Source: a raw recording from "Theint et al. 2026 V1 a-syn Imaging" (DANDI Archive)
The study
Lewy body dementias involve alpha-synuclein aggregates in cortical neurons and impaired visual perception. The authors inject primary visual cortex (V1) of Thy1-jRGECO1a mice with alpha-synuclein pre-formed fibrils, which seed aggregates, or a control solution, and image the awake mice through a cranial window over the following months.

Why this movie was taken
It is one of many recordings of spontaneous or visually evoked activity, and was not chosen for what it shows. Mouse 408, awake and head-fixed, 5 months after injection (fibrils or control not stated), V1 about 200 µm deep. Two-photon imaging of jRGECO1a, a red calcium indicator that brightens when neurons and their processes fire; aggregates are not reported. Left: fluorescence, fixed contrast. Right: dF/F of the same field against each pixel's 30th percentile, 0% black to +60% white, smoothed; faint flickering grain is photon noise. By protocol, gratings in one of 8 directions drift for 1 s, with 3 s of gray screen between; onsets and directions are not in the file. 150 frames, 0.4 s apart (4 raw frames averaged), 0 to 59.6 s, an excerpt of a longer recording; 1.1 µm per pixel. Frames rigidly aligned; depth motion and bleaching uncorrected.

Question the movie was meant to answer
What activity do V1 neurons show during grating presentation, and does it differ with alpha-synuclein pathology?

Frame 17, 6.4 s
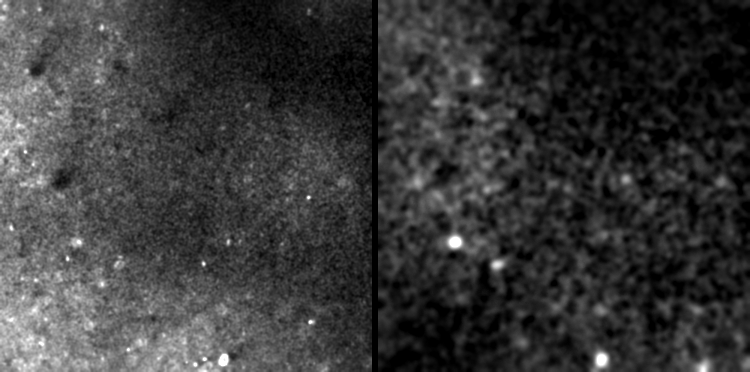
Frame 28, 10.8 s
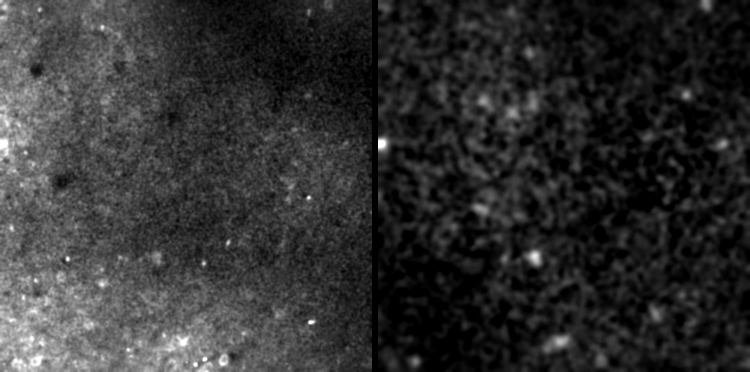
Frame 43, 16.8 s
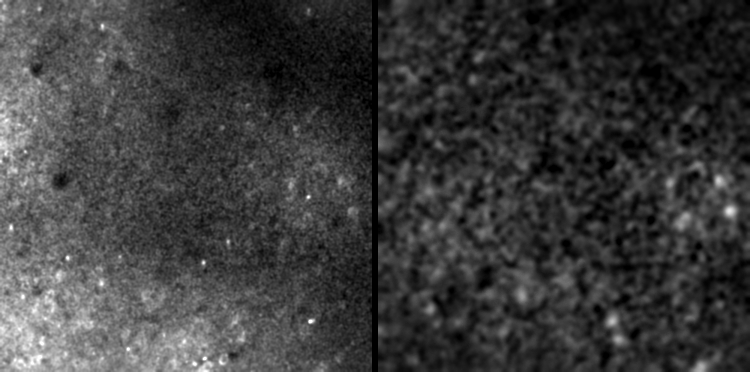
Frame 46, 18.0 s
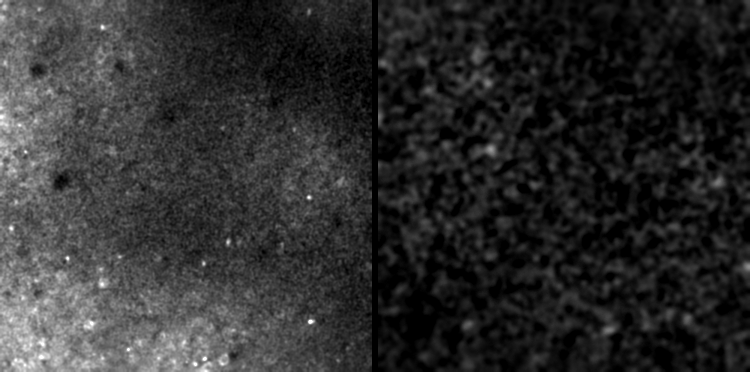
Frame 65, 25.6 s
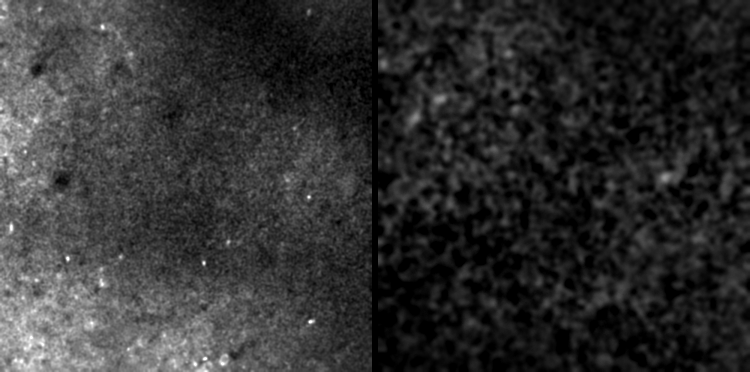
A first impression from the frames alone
The same pair of neurons fires together three times in a minute, and a distant top-edge cell follows. Seen: the pair brightens together at 6.4, 38.4-38.8 and 58.4 s and is near baseline between these events. The two spots sit at the same coordinates at 6.4 and 38.8 s. The top-edge cell is active at about 7.2, 38.8 and 58.8 s, within about 1 s each time. Inference: the gaps (about 32 and 20 s) are close to eight and five 4 s stimulus cycles, so all three cells may share a preferred direction. The later top-edge cell could have a longer latency, or a receptive field reached later by the drifting grating. A recurring internal ensemble is the alternative. Joint firing with a fixed order across most of the field is a specific pattern that could be tracked over months of pathology.

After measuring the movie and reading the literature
Two visual cortex cells respond to gratings together
Two neurons about 50 µm apart in one mouse's visual cortex light up together three times in a minute, each time at the same point of the 4-second grating cycle, which probably means both respond to the gratings; whether they prefer the same direction is untested, and a distant third cell that seems to follow them also fires alone.

What cannot be tested comes first: the file has no grating times or directions, and the source paper could not be opened. Whether other cells mark the three trials as the same direction was tried; the method finds repeated trial patterns in another mouse's movie but none here. Shared direction is therefore untested.

What is seen: one pair of soma-sized spots, 51 µm apart, brightens together in 3 of 3 large events at 6.4, 38.4-38.8 and 58.4 s, by 55-89%. Their traces correlate at 0.81, first of 7,555 pairs, and 0 of 2,000 shifted data sets of either kind reach 0.80. A plain count of joint events is not significant. The match is weaker outside the large events (r 0.40), and each cell sometimes rises alone.

The population itself shows a 4 s rhythm, the protocol's grating cycle, in this movie and one of three other grating movies, and in neither black-screen movie. Here 35 of 124 cells are locked to it, the pair included. All three joint events fall at one phase, 8 and 5 cycles apart. With them removed, that phase is still the pair's highest: 5 of 12 remaining cycles are raised, against 4 of 115 other frames (p = 0.001). So the pair is probably grating-driven. Similar tuning is the natural cause, but inferred. Against it, unusually tight pairs also occur in both black-screen movies, and a few weak joint rises fall off the phase, so an internal ensemble or recurrent amplification stays open.

The top-edge cell is not a shown follower. Three of its six events come without the pair, its lag runs from 0.34 to 0.87 s with 0.4 s frames, and some follower appears by chance in a third to a half of shifted sets.

Processing: this is a single optical plane, not a projection. Averaging four raw frames blurs timing, so simultaneity and order below 0.4 s are unresolved, but cannot create two separate flashing spots. The cycle is exactly ten averaged frames, so no aliasing is expected. The clip is 60 of 150 s, so three events may misstate how exclusive the pair is. Alignment leaves at most 0.4 px; out-of-plane movement would not pick two spots.

The nearest known result is that neighbouring mouse V1 cells share tuning over about 38 µm (PMC4974656); grating-tied co-active groups are also described (PMC11015011). Nothing is left as new beyond one more example, and nothing here bears on alpha-synuclein.

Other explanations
1. Internally generated ensemble, or stimulus-triggered recurrent amplification (about 20%). For: tight pairs also stand out in 2 of 2 black-screen movies; off-phase joint weak frames 24, 133-134. Against a stimulus-independent version: 3 of 3 large events and 5 of 12 other cycles on one phase; population activity is ordinary at 38.8 and 58.4 s (49th, 54th percentile). Amplification of a visual response is not separable.
2. A and B are compartments of one neuron (about 10%; overlaps with the others). For: reliability-corrected r 0.90 over the clip. Against: 0.55 outside the large events; A>B at frame 17, B>A at frame 98; at frame 134 both halves of B rise (3.7, 3.4 SD) and A does not (0.5, 0.8); soma-sized footprints. Moderate evidence: halves share the 1 px smoothing and there is 1 clear solo event.
3. Movement, focus, light, or processing (<3%). See full report: averaging and excerpting cannot make two isolated spots flash, but limit timing and event number.
4. Chance for the pair (<2%): 0 of 2,000 in either null, though the count test is not significant.
5. T as a coincidentally active cell (about 60%) against a real later or different-receptive-field response on those trials (about 40%): 3 of 6 T events are without the pair, lag not constant.

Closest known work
Nearest: PMC4974656 (Spatial clustering of tuning in mouse V1), passages read, a check. Same: nearby mouse V1 pyramidal cells tend to share tuning, length constant 38 µm, which suits a pair 51 µm apart. Differs: flashed gratings, thousands of cells, GCaMP6, tuning measured directly. Left as new: nothing beyond one more example, with tuning unmeasured.
- PMC11015011 (Stimulus encoding by specific inactivation), passages read, checks. Same: awake mice, layer 2/3 V1, eight drifting directions in random order, recurring co-active groups tied to orientation. Differs: known stimulus times, whole groups.
- PMC8376248 (Long-term stability of cortical ensembles), passages read, a check. Same: co-active V1 neurons, evoked and spontaneous, circular-shift tests; tracked up to 46 days. Differs: no pathology.
- PMC6181368 (Thy1-jRGECO1a mice), passages read, a check. Same: indicator line, single-trial responses to 8-direction gratings, 75th-percentile peak 95%, so 55-89% is ordinary. Differs: lightly anaesthetised.
- PMC8643497 (alpha-synuclein fibrils, cortical circuit), passages read, a check. Same: fibril seeding, pairwise correlations raised during whisking. Differs: somatosensory cortex, striatal seeding; our mouse's group is unknown.

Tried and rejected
- Same-direction test from other cells: no usable signal in this movie, although the method works in movie 698.
- Thresholded joint-event count: not significant for the exclusive pair.
- First trial-shift null was inflated because A and B could take the same shift (95th percentile 0.81); redone with unequal shifts. The a check shift statistics for other movies are replaced by a check.
- Registering this field to the two other movies of this mouse: failed.
- Light leak, drift, duplicates, saturation: checked, not the cause.
- T as a fixed follower: not demonstrated.
- 4 s rhythm in every grating movie: came out against; only 2 of 4 grating movies show it.

